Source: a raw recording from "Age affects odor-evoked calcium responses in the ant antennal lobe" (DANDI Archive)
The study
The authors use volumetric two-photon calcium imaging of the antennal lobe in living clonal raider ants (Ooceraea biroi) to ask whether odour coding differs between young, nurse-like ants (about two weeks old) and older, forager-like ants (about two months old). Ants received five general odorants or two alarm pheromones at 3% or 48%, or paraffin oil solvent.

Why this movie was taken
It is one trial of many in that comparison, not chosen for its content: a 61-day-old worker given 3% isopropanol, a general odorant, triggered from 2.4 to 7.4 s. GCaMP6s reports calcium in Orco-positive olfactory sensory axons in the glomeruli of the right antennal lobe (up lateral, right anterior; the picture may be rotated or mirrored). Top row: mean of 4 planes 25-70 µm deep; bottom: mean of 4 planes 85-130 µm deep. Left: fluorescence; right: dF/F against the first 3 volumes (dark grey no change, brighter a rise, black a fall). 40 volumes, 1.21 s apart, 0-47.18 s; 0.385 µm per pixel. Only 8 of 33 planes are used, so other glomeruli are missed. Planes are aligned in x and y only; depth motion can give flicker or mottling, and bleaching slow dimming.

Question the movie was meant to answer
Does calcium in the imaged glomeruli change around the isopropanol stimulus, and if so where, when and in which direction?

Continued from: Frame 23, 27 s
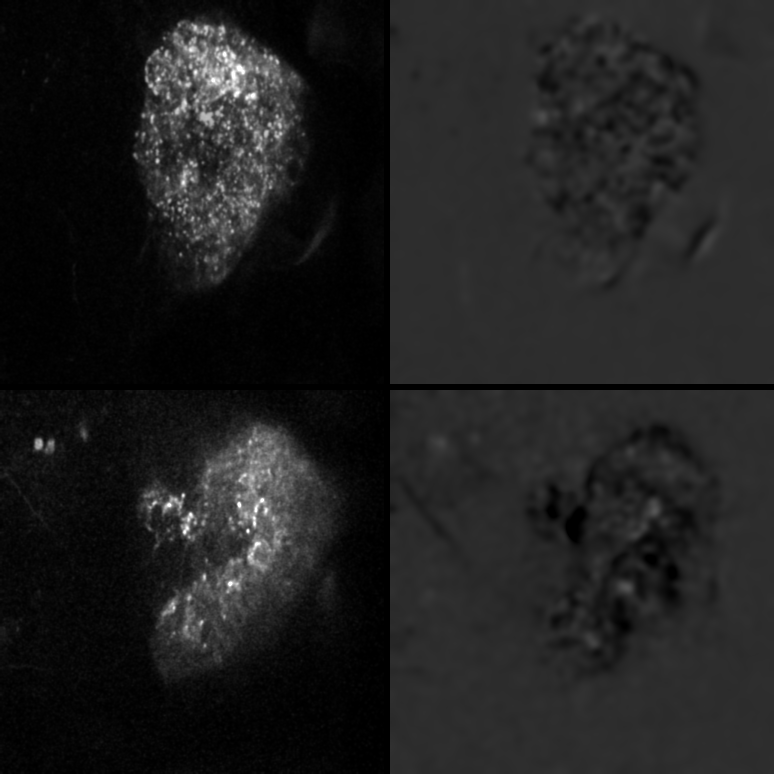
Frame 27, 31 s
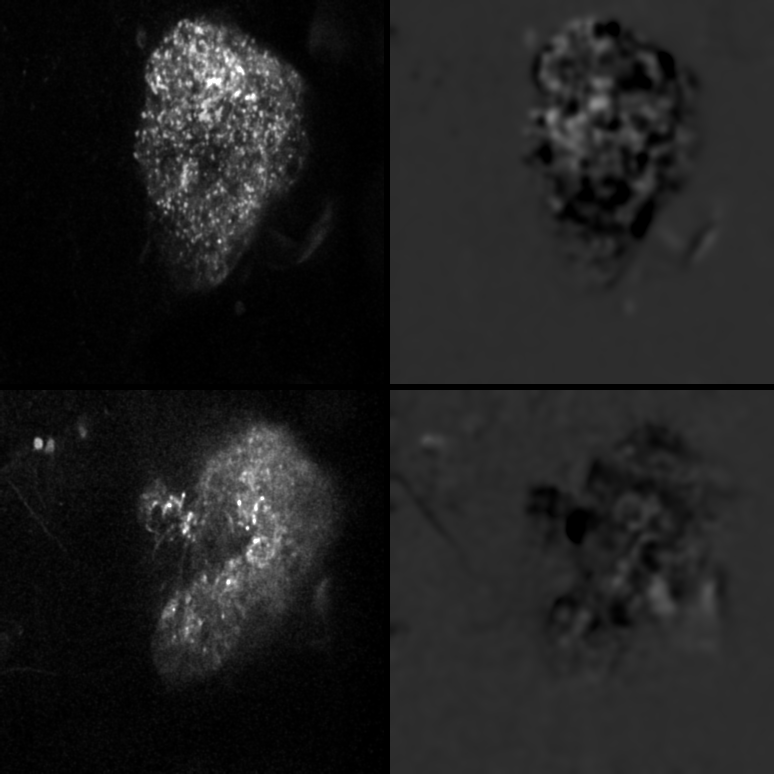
The lobe rests for about three volumes and is then displaced a fifth time, and about 24 s after the odour ended the sensory terminals still show no convincing response. A compact dark patch appears at 28 s on the lateral rim of the shallow neuropil, shrinks at 29 s and is nearly gone by 30 s. It is probably a local tilt or overshoot, although a brief calcium fall there cannot be excluded. The deep neuropil stays mostly below baseline meanwhile, probably from incomplete return plus some bleaching.

A small labelled spot medial to the shallow lobe appears at 30 s, so the tissue may already be shifting. By 31 s the medial shallow band is dark, the mid-posterior rise is back, and the process anterior to the deep lobe brightens beside a patchy rise in the deep anterior-medial neuropil. The shallow pattern repeats earlier shifts, again favouring movement.

The small deep cluster keeps its strong dark spot facing the main neuropil, so its local change persists.

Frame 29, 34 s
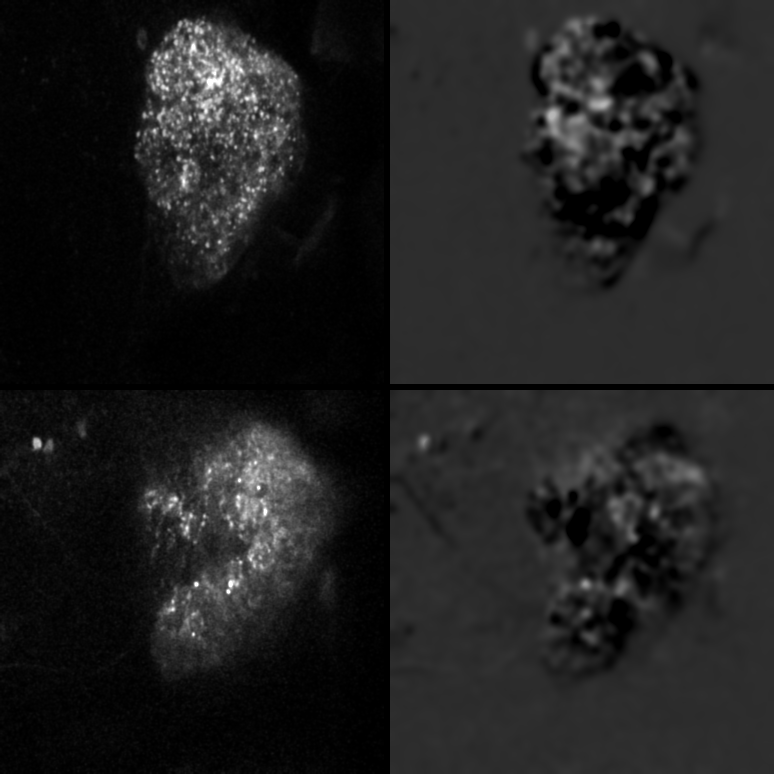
The lobe is pushed progressively further along its fifth displacement, and about 26 s after the odour ended the sensory terminals still show no convincing response. The change builds over two volumes: the medial shallow band is still limited at 33 s, then widens and darkens by 34 s as the mid-posterior rise brightens and a new dark patch opens near the lateral-anterior rim.

In the deep neuropil, the anterior-medial rise and the labelled process beside it are lost by 33 s, just as the lateral-anterior and central rises emerge; these strengthen by 34 s beside a dark central-anterior strip. This order supports my earlier idea that the thin process crosses its best focus and leaves it as displacement grows. The rises resemble those at 25 s, so they probably mark tissue reached again at similar depth, although added calcium cannot be excluded.

The small deep cluster breaks into several dark spots and again trails strands medially, as at 25 s. Its axons are therefore displaced now, on top of the dimming already seen in place at 27-30 s on the side facing the main neuropil.

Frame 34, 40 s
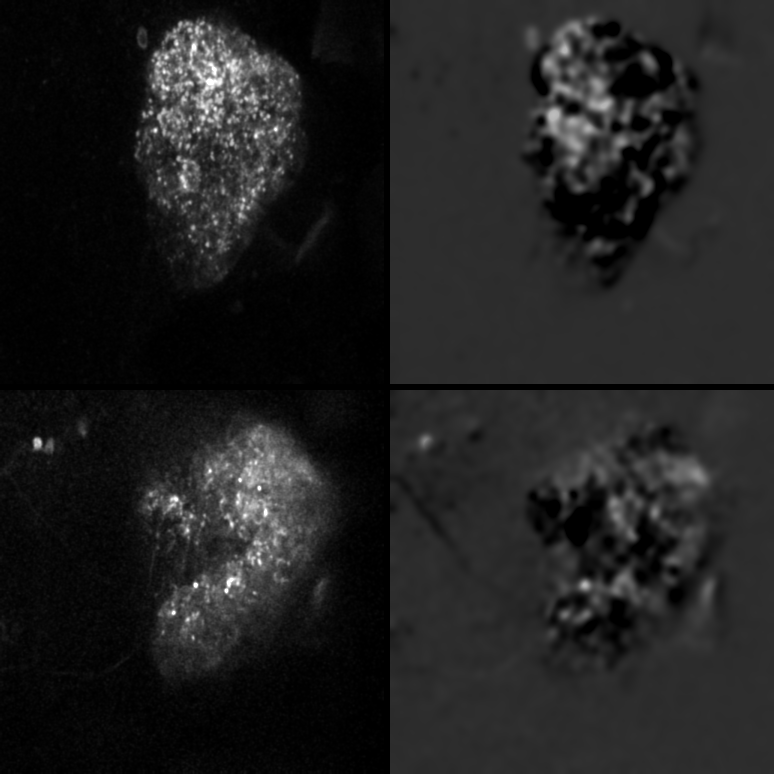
The lobe now holds its fifth displacement for about six seconds, much as it did from 12 to 18 s, and the sensory terminals still show no convincing response about 33 s after the odour ended. The medial shallow band stays dark and the mid-posterior rise stays bright, spreading somewhat by 40 s while most puncta keep their places. The ant has probably taken up a sustained posture or internal pressure again. The posterior-lateral fibres that brightened during the odour stay dim, so displacement alone does not light them up.

Small shifts continue within this hold. The labelled process anterior to the lobe brightens at shallow depth at 36-38 s, then returns near baseline. Its deeper part appears at 38 s, nearly vanishes at 39 s and returns at 40 s, so it seems to move back and forth through focus rather than crossing it once, as I suggested at 34 s.

The deep lateral-anterior rise strengthens slowly. Gradual tissue creep probably explains it, although a late calcium increase unrelated to odour remains possible. The small deep cluster stays dark, most on the side facing the main neuropil, and its medial strands are sharper by 40 s, so its axons remain displaced.

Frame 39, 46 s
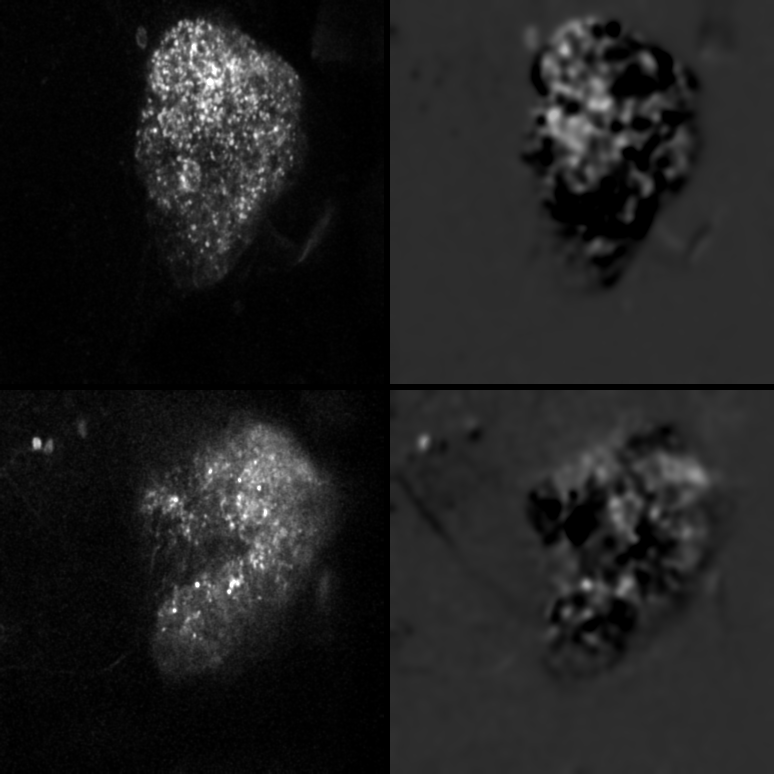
The lobe stays in its fifth displaced position, now held for about 12 s, and the sensory terminals still show no convincing response about 39 s after the odour ended. Shallow puncta, the medial dark band and the mid-posterior rise barely change. The deep lateral-anterior rise has stopped strengthening, as expected if tissue creep has levelled off, although steady late calcium remains possible.

Small shifts continue. The labelled process anterior to the deep lobe drops to near baseline by 41 s and stays weak, while its shallow part remains visible and gains a paired rise and fall in dF/F, as a laterally shifting fibre would. The small deep cluster stays dark, with fainter medial strands by 46 s.

This trial therefore gives no clear evidence that 3% isopropanol recruited the imaged glomeruli. Movement during and after the pulse could hide a weak or brief response, and unsampled glomeruli could have responded. The clearest stimulus-timed calcium signal was in the fine fibres outside the lobe, whose neurons are unidentified and which have stayed quiet since their rise ended at about 15 s.

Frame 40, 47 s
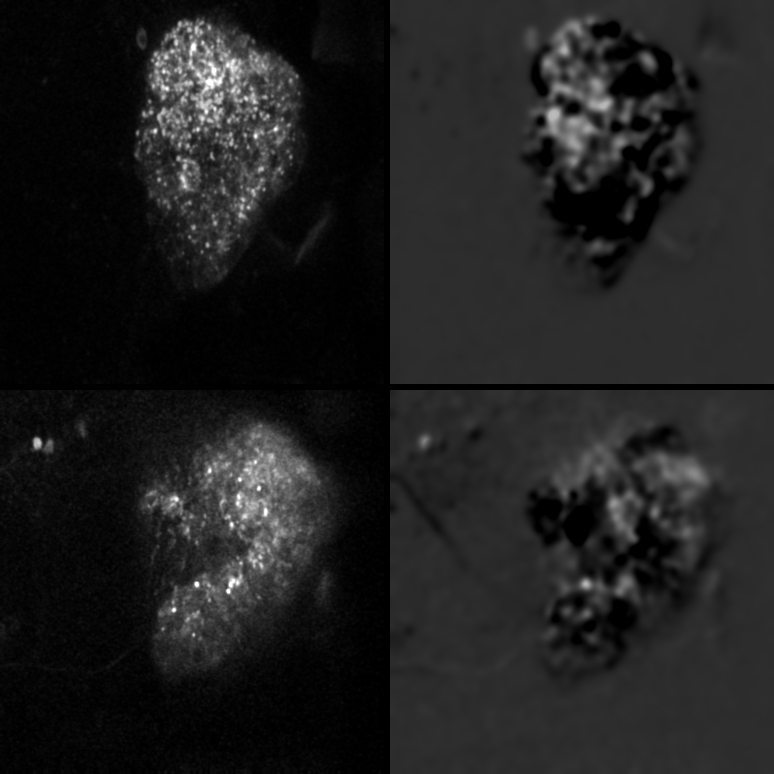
The lobe ends the trial still in its fifth displaced position, and nearly 40 s after the odour ended the sensory terminals show no new calcium change. The shallow puncta, medial dark band and mid-posterior rise are almost identical to those at 46 s. The deep lateral-anterior and central rises also hold, with no further strengthening, which fits tissue creep having levelled off but cannot exclude steady late calcium.

The few visible changes are mainly in fibres outside the neuropil. The fibre posterior to the medial lobe, faintly visible on and off through this hold, shows over a longer stretch than at 46 s, while the paired rise and fall along the shallow process anterior to the lobe largely disappears. Opposite changes in separate fibres probably reflect a slight shift or tilt, not shared activity.

The small deep cluster ends below its baseline brightness, its puncta facing the main neuropil at about half and its hooked strands at about four fifths. Its strands are rearranged while the lobe is displaced, so the final level cannot separate displacement from reduced calcium. The dimming seen near rest, in unmoved strands, is the better evidence for a real decrease.

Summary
Orco-positive sensory axons carry odour signals from the antenna into antennal lobe glomeruli. Effective odorants make them fire and admit calcium, which GCaMP6s reports as input to the lobe. Here the terminals rested until about 2.4 s, then the lobe shifted within one volume at 4 s, about a second after the odour trigger. At 5 s, with the lobe largely back, fine beaded fibres outside it, posterior and lateral, brightened in place by about three quarters. They stayed bright through the pulse, faded from 8 s and were back at baseline by about 15 s. No glomerulus-sized rise built up in the lobe through 7 s. Further lobe shifts came at 8 s and 12 s (held to 18 s), from 22 to 25 s, and from 31 s to the end, with partial or near-complete returns between. Each brought back much the same pattern: rearranged puncta, a dark medial shallow band, and usually a mid-posterior shallow rise and a deep lateral-anterior rise. Depth displacement by body or gut movement is the likeliest cause. The small deep cluster dimmed by 7 s, first in its hooked strands, which later partly recovered, then on the side facing the main neuropil.

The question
The movie answers only partly. No imaged glomerulus shows a convincing calcium rise tied to 3% isopropanol. In the 5-7 s frames puncta mostly held their places and no patch grew. The best candidate within the lobe, the deep lateral-anterior rise at 4 s, vanished at 5 s and returned at 8, 12, 22 and 31-47 s with displacement, mostly long after the odour. A stimulus-timed rise did occur outside the lobe, in the posterior-lateral fibres. It began 1.2-2.4 s after the trigger, kept its pattern while the lobe moved, and did not return with later displacements. It need not be isopropanol-specific, because the same ant's fibres also rose, more weakly, to ethylpyrazine. The cluster's dimming began during the pulse with its strands in place, so a calcium decrease there is possible but unproven. Movement at 4 and 8 s could hide weak or brief responses, and unsampled glomeruli may have responded.

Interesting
1. The posterior-lateral fibres responded while the imaged glomeruli seemed quiet. They rose at the same volume in this ant's other isopropanol trial, and weaker, later rises appeared nearby in two other ants, so a real response is likely (high confidence). Whether they carry odour, airflow or arousal signals is open; in honeybees clean air pulses alone activate the antennal lobe (PMC8691435). Solvent-only and no-puff trials, plus tracing these fibres to their cell bodies, would test it.

2. The hooked strands of the small deep cluster stayed about 30% dim when the lobe neared rest (11, 19, 21 s) although their outline was unchanged. By 27-30 s they had partly recovered while the side facing the main neuropil had dimmed. Reduced calcium in groups of axons is plausible (low to moderate confidence); slight depth change or local bleaching is the alternative. Tracking all 33 planes with a calcium-insensitive second label would separate them.

3. The first two lobe shifts each came about a second after a stimulus switch. The ant may react to odour or airflow, but the later shifts without a switch make this uncertain (low confidence). Filming the body and antennae across odour, solvent and no-puff trials would test it.

4. Displaced terminals formed rings, in the shallow posterior-medial neuropil and in the central deep neuropil, clearest at 25 s. Sensory axons may line the outer shells of ant glomeruli, as in honeybees (moderate confidence). Imaging fixed lobes with synaptic and projection-neuron labels would test this.

